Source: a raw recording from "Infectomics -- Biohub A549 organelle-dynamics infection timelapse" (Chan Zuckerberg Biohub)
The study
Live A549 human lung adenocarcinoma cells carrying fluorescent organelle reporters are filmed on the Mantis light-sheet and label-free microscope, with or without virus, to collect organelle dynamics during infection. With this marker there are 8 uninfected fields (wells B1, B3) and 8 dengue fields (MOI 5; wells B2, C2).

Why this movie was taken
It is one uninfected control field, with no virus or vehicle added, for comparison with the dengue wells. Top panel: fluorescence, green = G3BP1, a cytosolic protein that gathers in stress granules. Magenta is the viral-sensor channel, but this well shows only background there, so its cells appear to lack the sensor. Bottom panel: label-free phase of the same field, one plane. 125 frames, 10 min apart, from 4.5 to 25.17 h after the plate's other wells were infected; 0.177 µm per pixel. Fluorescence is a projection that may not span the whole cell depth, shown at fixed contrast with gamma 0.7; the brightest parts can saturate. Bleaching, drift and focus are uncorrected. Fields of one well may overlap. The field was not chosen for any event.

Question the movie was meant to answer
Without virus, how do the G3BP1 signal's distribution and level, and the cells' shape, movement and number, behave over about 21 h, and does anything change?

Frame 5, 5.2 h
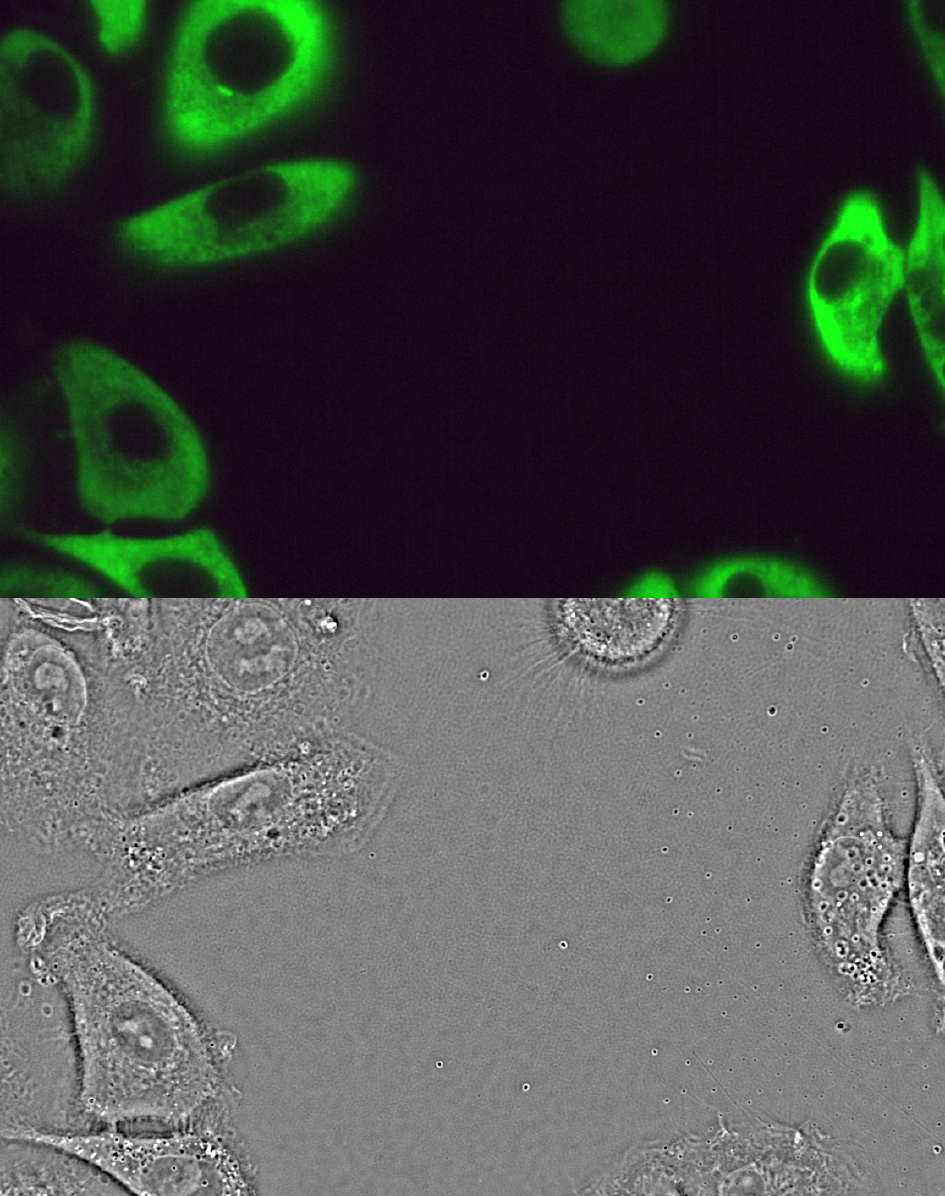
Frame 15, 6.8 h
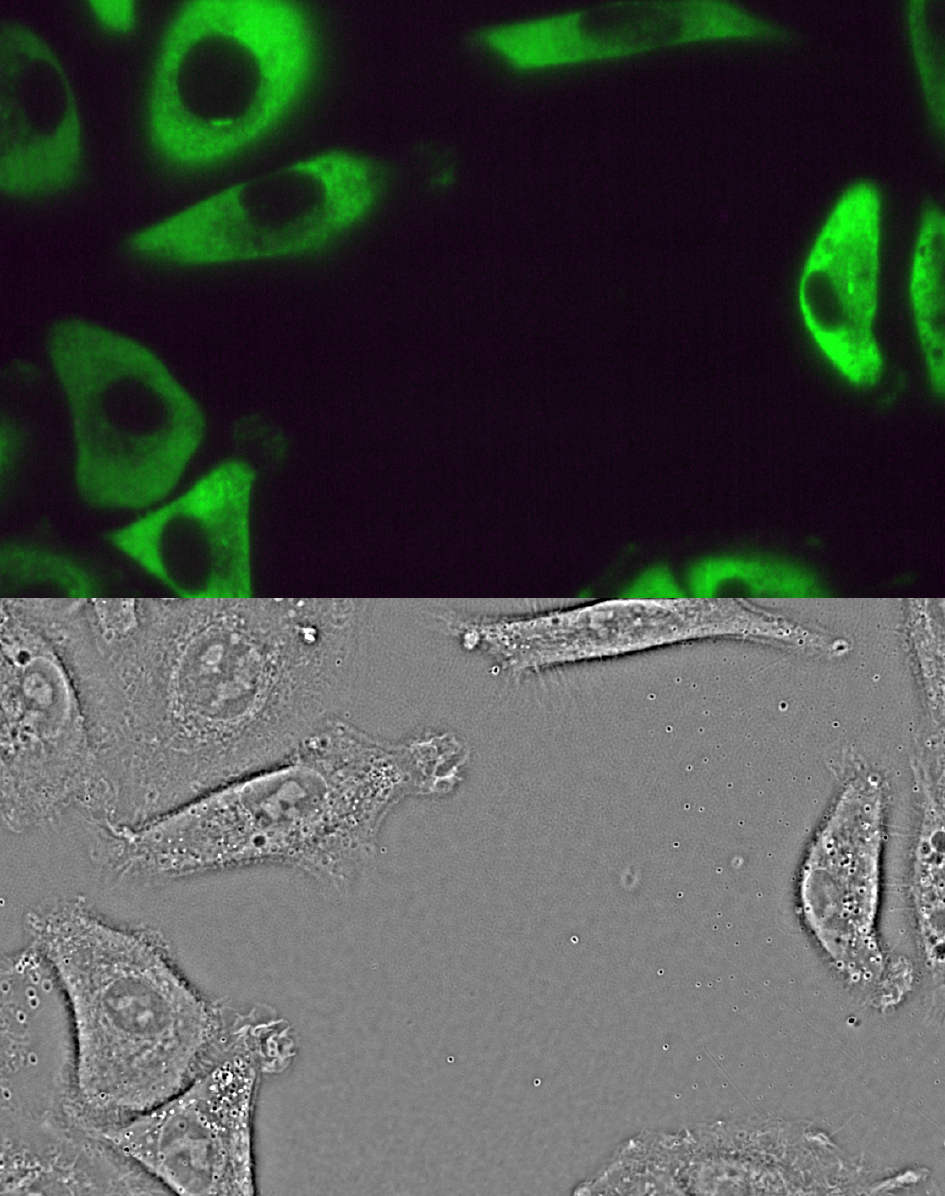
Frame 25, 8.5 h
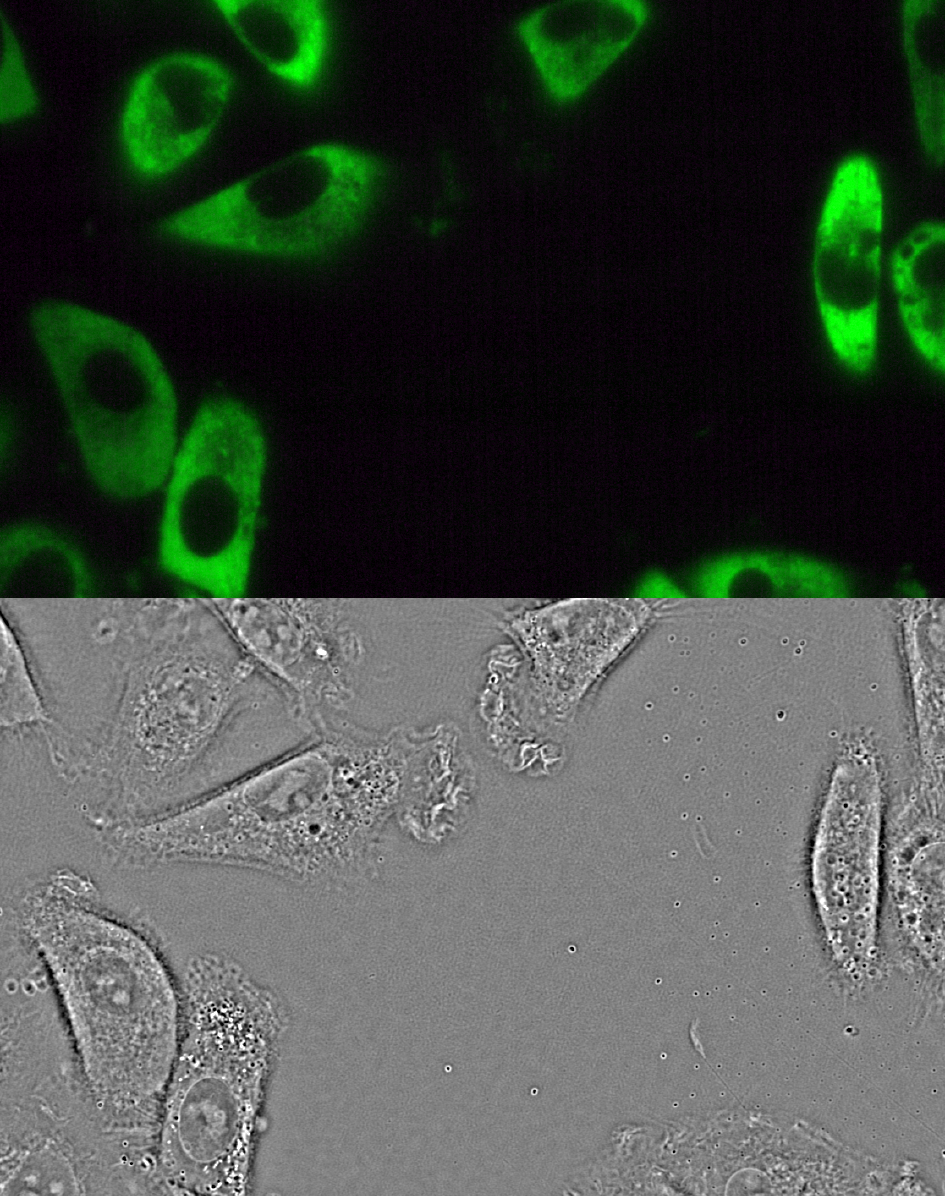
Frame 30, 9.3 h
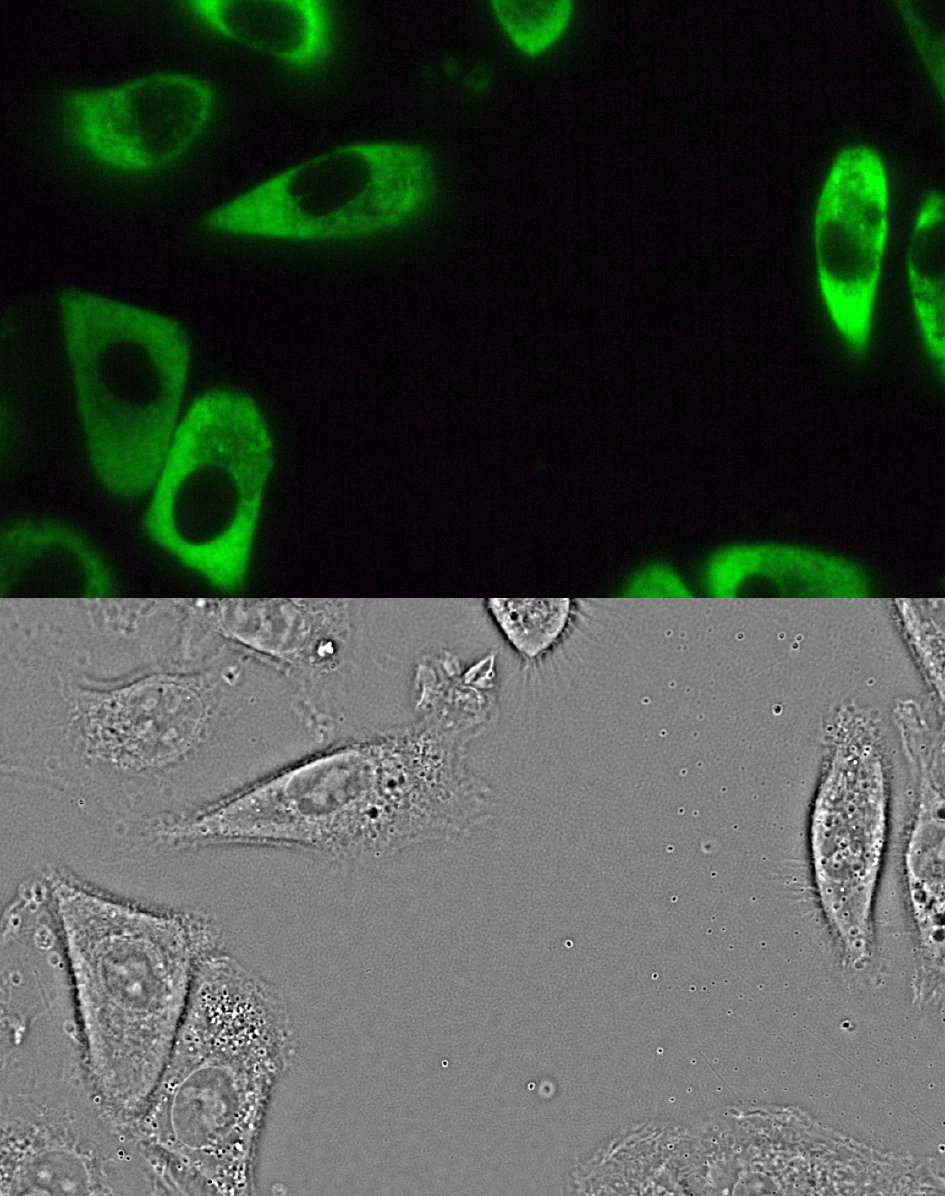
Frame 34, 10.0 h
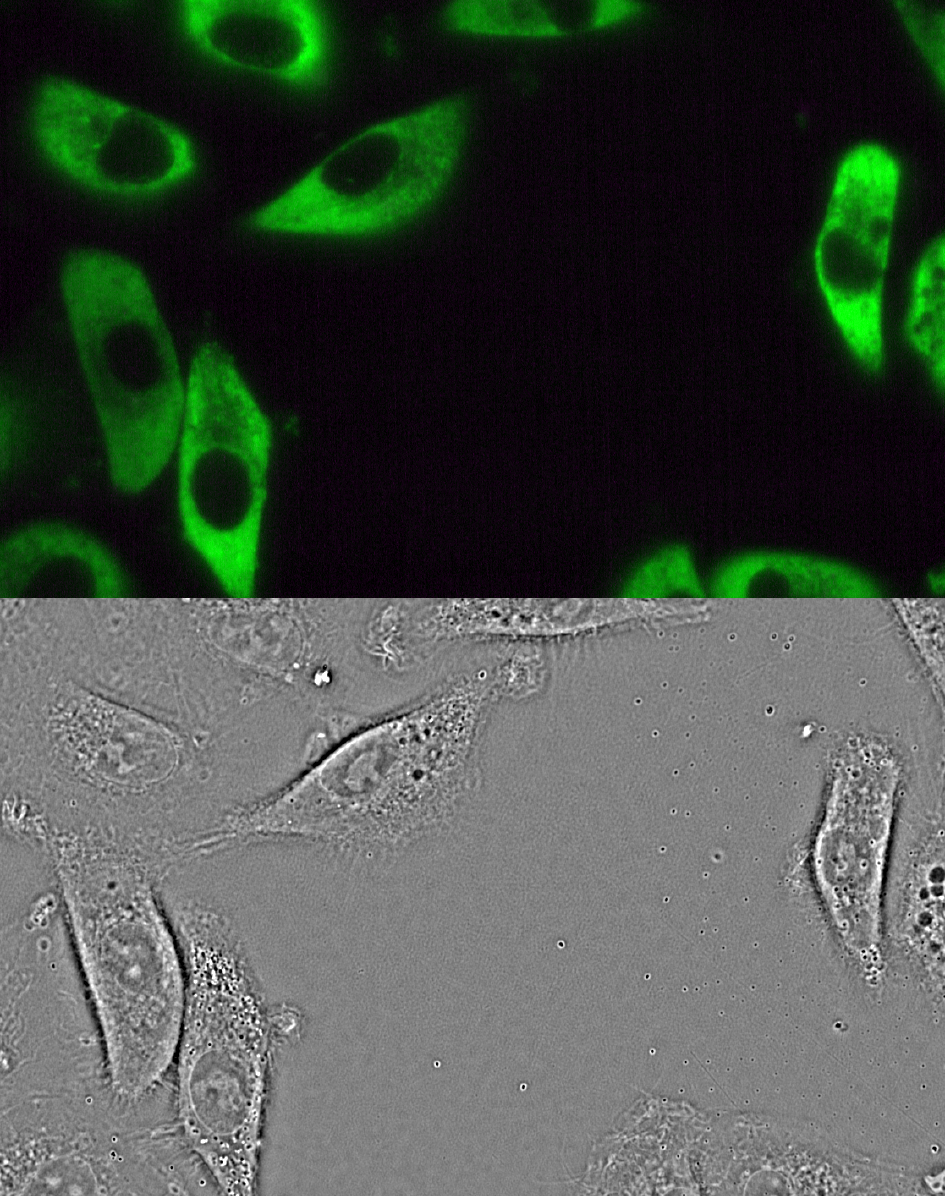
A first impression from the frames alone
Divisions that bleb visibly seem to respread fast, while smooth divisions give daughters that stay round. Seen: the upper-edge (5.7 h), uppermost (8.0 h) and flat (22.7 h) cells bleb strongly around division, and their visible products flatten within roughly 20-30 min. The dimmer lower-left cell divides with smooth outlines (13.5-13.8 h), and its daughters spread slowly or repeatedly fail. The vesicle-filled cell shows no obvious blebbing at 21.5-21.7 h, and one daughter stays round for over 2 h. The smooth dividers came from narrower parents in contact with neighbours; the blebbing ones were mostly broadly spread. Inference: the parent's spread area or remaining adhesions may govern both cortical blebbing and re-adhesion. There are only five divisions, and blebs lasting under 10 min could be missed.

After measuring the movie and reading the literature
Mother's flatness, not blebbing, goes with daughter respreading
In this movie the dividing cells that bubbled were the ones whose daughters flattened fast, but over 23 divisions in six movies bubbling showed no clear link with flattening, while in the 20 whose mother could be measured all 10 flatter mothers had fast-spreading daughters against 3 of 10 taller ones.

First, what could not be tested: no adhesion marker, no fast imaging and no second blinded scorer were available, so nothing here shows cause. And the test the reader asked for, whether blebbing predicts respreading across more divisions, came out negative.

When an animal cell divides it rounds up, stays tethered by thin retraction fibres, cleaves, often blebs briefly, and its daughters flatten. The reader saw five divisions in an uninfected A549 field: three blebbed and their daughters flattened within 20-30 min; two were smooth and left round daughters. Those descriptions broadly hold in 5 of 5, although some sisters are hidden by the frame edge.

I then scored 18 more divisions, 16 in four other uninfected fields and two in a dengue field. Over all 23, strongly blebbing divisions spread fast in 6 of 9 and the others in 9 of 14. In the other uninfected fields it was 1 of 4 versus 9 of 12, opposite to the claim but not significant. Bleb score did not follow a phase-contrast measure of daughter roundness (rho=-0.16, n=23). Some measurements lean the reader's way: both dengue divisions bleb and spread fast, and after allowing for mother shape a weak trend remains (partial rho -0.23, p=0.33; -0.43, p=0.14, without edge-cut cells). A weak link is therefore not excluded, especially as 10-min frames can miss blebs.

The reader's suggestion about the mother's spread area fares better for respreading, not for blebbing. Among 20 divisions with a measurable mother, the flatter half gave fast daughters in 10 of 10 and the taller half in 3 of 10; in other uninfected fields, 8 of 8 versus 2 of 7. Mother and daughter halo contrast correlate (rho=0.76, n=20), still at 0.66 after allowing for surroundings. Mother flatness did not predict blebbing (rho=-0.05).

Flatness was read from single-plane phase halo, not traced area. Focus or a lasting cell trait could contribute, and one fast cell, m1, contradicts the index. Nor does mother shape explain sisters that differ: in pair B one spreads in 20 min while its blebbing sister stays compact for about 11 h.

The likely reason, inferred, is that daughters refill the mother's adhesive footprint along retraction fibres, as Ganguli et al. describe in MCF10A. The archive record has no paper and says nothing about division. What remains is a correction: the bleb rule is a small-sample pattern, and the flatness link is probably a case of known mitotic memory.

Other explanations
1. Blebbing and respreading are linked (the reader's association). For: 5/5 in main; 2/2 dengue divisions bleb and spread fast; a weak residual trend in its direction after allowing for parent halo, partial rho -0.23 (p=0.33, n=20), -0.43 (p=0.14, n=13 without edge-cut cells). Against: 1/4 versus 9/12 fast elsewhere, partial +0.09 in other uninfected fields. A weak link is not excluded. About 15%.

2. Blebs missed at 10-min sampling. Smooth scores (G, M, O, S) may be false, which weakens the null. It does not explain strongly blebbing A, B and I, each with a compact daughter at 60 min. Sufficient alone: about 15%.

3. Parent-daughter match caused by surroundings, focus or a lasting cell trait. Surroundings alone: rho 0.58; parent still 0.66 after allowing for them. A lasting trait such as size or adhesiveness cannot be separated from footprint memory with these data. About 35% as main cause of that match.

4. Parent spread also governs blebbing. Bleb score versus parent halo rho=-0.05, p=0.83, n=20; the main movie alone gave -0.89 (p=0.11), so the reader's impression was fair there. Not supported overall.

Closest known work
Nearest: PMC7614879 (opened, passages; Ganguli et al. 2023). Same: daughters respread along retraction fibres into the mother's footprint, a memory of interphase shape; Ras activation, which breaks fibres, changes respreading. Differs: MCF10A with induced HRas-V12; the passages I read do not compare blebbing with respreading, nor natural differences in mother flatness.

PMC4807848 (opened, passages). Excess surface from rounding stored in bleb-like protrusions. Differs: detached CHO cells and models; here bleb score did not follow parent flatness.

PMC8490981 (opened, passages). Loss of actin at anaphase poles; cites polar respreading aiding division. Differs: mechanism of polarisation.

PMC10104879, PMC9106588: listed abstracts only, on integrin and focal-adhesion control at mitosis.

Left as new: at most the small-sample separation of blebbing from respreading in unperturbed A549.

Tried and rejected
- Bleb score as predictor of spreading: no association by eye or halo; weak residual trends reported under rivals.
- Bleb score versus parent halo: none.
- Surroundings as sole source of the parent-daughter match: not enough.

Needed but not run: blinded second scoring; traced footprint areas (margins of flat cells too faint, neighbours touch); formal neighbour-contact scoring (by eye, G, H, O and S had neighbours and still spread by 30 min); faster imaging; adhesion marker. The halo index was chosen after I had seen the divisions, and positions were placed by eye.

Left out: edge-cut or partial divisions F, R, T, U, and Q, which rounded without dividing.

Artefacts: phase is one plane, so tall cells give a stronger, partly out-of-focus halo. That makes halo a height proxy, but also lets focus affect parent and daughter together. The fluorescence projection was not used for bleb or spreading scores. Field edges hide some sisters; dropping edge-cut divisions strengthens the parent result (7/7 versus 0/6). 10-min sampling can hide blebs.

Literature searches found no direct comparison; weak evidence, since older work is outside the set.

